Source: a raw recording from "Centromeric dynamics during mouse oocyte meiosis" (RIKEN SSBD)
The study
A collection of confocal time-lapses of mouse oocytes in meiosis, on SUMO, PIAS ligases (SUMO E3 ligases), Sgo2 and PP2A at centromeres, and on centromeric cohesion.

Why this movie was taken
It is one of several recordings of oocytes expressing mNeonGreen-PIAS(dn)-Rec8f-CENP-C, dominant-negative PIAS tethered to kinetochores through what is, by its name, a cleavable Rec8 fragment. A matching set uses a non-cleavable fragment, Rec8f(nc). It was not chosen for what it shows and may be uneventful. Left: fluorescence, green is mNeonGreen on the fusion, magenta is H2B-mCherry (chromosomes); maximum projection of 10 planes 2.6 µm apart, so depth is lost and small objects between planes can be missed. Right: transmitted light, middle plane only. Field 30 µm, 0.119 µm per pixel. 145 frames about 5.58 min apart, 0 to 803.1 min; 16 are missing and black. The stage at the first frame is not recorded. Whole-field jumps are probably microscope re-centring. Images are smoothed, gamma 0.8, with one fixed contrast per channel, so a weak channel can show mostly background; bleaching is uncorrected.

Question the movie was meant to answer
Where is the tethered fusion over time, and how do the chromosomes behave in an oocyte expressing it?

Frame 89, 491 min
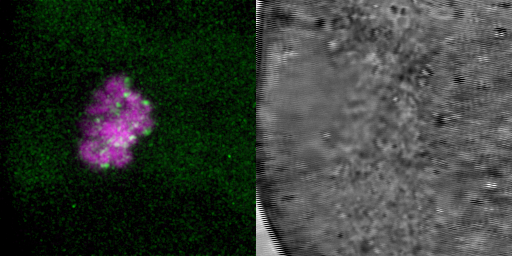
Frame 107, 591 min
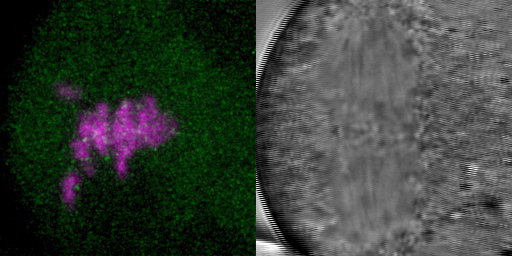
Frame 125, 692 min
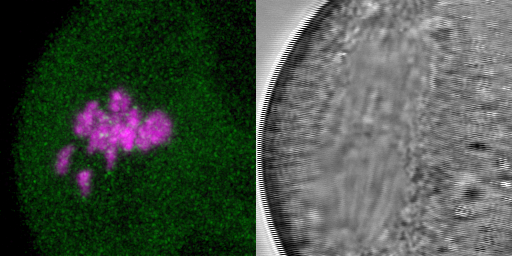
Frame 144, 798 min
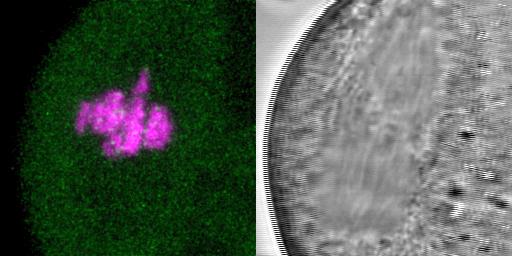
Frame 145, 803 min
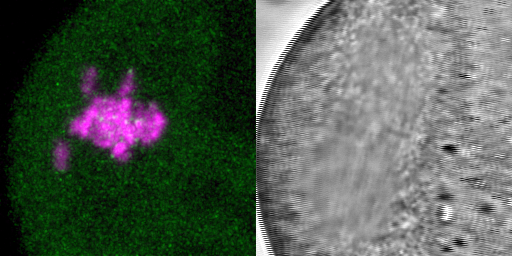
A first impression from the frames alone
Slender chromosomes repeatedly leave the meiosis II plate and appear in alternate spindle halves. Seen: slender bodies lie off the band in one half at 619, 664 and 692-708 min, toward the opposite pole at 641, 753 and 775 min, and one in each half at 803 min. Few or none are off the band at 686 and 731 min. At 619 min three bodies are off the band at once, two in one half and one near the opposite pole, so a single stray dyad cannot explain it. The spindle stays bipolar and most chromosomes stay in the band. Established: a single chromatid has no sister to bi-orient against and tends to attach to one pole at a time. Inference: repeated capture, detachment and recapture of single chromatids, possibly after loss of centromeric cohesion at anaphase I. Misattached intact dyads under unstable attachments would look similar. Identity cannot be followed between 5.6 min frames.

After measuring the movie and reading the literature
Stray slender chromosomes wander across an egg's spindle
In this one mouse egg, one to three thin chromosome bodies are outside the main row in 32 of 40 usable frames, now in one half of the spindle and now in the other, and the movie cannot tell whether they are separated single chromatids or whole chromosomes that are badly attached.

A mouse egg awaiting fertilisation normally holds twenty two-chromatid chromosomes (dyads) in a row. The tests that would identify the bodies here, centromere counts or spreads, cannot be run: green signal on them is at background. Their identity and the cause are untested.

What is seen. In this one oocyte most chromosomes form a band from about 560 min, but one to three slender bodies lie outside it in 32 of 40 usable frames: one half of the spindle in 23, the other in 19, both in 10. Across eight other segmentation settings the count is 26-33 of 40. Occupancy changes side several times. Projection, excerpting or the black frames do not create this: every frame was viewed, none is repeated, bodies lie up to 14 µm from the band, and polar-body chromatin is separate. Projection can, however, merge or hide bodies, make a flat dyad look thin, and make a body beside the band look detached or attached. Corrections to the first reader: one body is already unaligned in prometaphase II, so it had not left a plate; bodies stay on one flank; three separate bodies are clear at 608 and 630 min rather than 619.

What they are. Thinness (44 of 45 views at or under 1.7 µm) favours single chromatids. DNA content does not: their median 2.76% of H2B signal equals that of chromosomes in the same oocyte in prometaphase II (2.67%), exceeds that in clean oocyte L33 (2.04%), and is almost twice that of stray bodies in L5 (1.46%); scaled to MI bivalents it is about 4.2%, nearer a dyad. A looser measure scales to about 2.9%. My earlier comparison with three chosen broad bodies was selective. I therefore put at least one single chromatid at about 50% and badly attached intact dyads at about 40%.

Other movies. Among cleavable-tether oocytes only L33 is comparable; it has a tight plate (3 of 38 frames with a body; up to 23 of 38 at stricter thresholds, not inspected singly). Both uncleavable oocytes opened have stray bodies: L5 in 26 of 36 frames, L10 in 54 of 54. This would fit cohesion loss, but counts are tiny and controls absent.

Literature. The likely source, Ding et al. 2018, could not be read; its SUMO and PIAS result is known second hand. PMC9858517 reports single chromatids moved to opposite sides of the equator in mouse eggs, and PMC8629431 shows unsplit univalents moving back and forth on an MII spindle, so movement alone does not identify chromatids.

Verdict: a real movement of a known kind in one oocyte, with the identity of the moving bodies unresolved.

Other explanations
1. Intact dyads that are syntelic or unstably attached: about 40%. For: H2B shares above; one body is off the band from prometaphase II; all keep to one flank; the lower body at frames 108-110 looks two-stranded. Against: thinness in 44 of 45 views.
2. A mixture of a dyad and chromatids is possible and falls within the 50% where at least one body is a single chromatid.
3. Chromosome fragments, extra chromosomes from anaphase I, or polar-body chromatin in projection: about 10% together. Against: no obvious laggard in frames 76-79; the polar body is separate and last in view at frame 103; bodies lie within green cytoplasm.
4. As the upstream cause, phototoxicity or overexpression rather than the tethered PIAS(dn): not excluded. L33, imaged alike, has a tight plate, but it is one oocyte.

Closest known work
PMC9858517 (passages opened), nearest: mouse metaphase II eggs with partial Rec8 depletion; about 62% of misaligned chromatids return to the equator within 3 h, and single chromatids are 'frequently repositioned to opposite sides of the spindle equator'. Same: egg stage, movement, H2B live imaging. Different: direct Rec8 depletion, better resolution, and bodies identified as chromatids, which is not possible here. Left as new: only the setting, an oocyte with a cleavable PIAS(dn) tether (1 oocyte).
PMC12618256 (opened): REC8 degron gives a few single chromatids per egg, depending on dose.
PMC3898714 (opened): chromatids from Rec8 cleavage, and univalents, move from one end of the meiosis I spindle to the other.
PMC8629431 (opened): univalents on an MII spindle move back and forth while host dyads stay aligned, so unsplit mono-oriented chromosomes can behave the same way.
PMC12436617 (opened): single chromatids in metaphase II after uninhibited separase; cites Ding 2018.
PMC6680117 (opened): normal MII dynamics, with stable attachments from the end of prometaphase II.

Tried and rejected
Counting centromeres in green: too close to background. Telling chromatid from dyad by H2B share: depends on method and does not discriminate. The first version's claim of 'half to 0.6' of a dyad's signal is withdrawn: against the three hand-picked bodies the ratio is 0.38-0.64, and against larger reference sets it is 1.0 or more. Testing whether overlap in the band hides signal: total signal does not drop from prometaphase II (2300-2430 at frames 94-100) to metaphase II (2100-2420 at frames 102-120), so no strong overlap bias is evident. Faulty segmentations not used: frames 99 (50%) and 142 in a check, frame 145 (90.4%); some reference values in a check also include fragments or merged bodies.

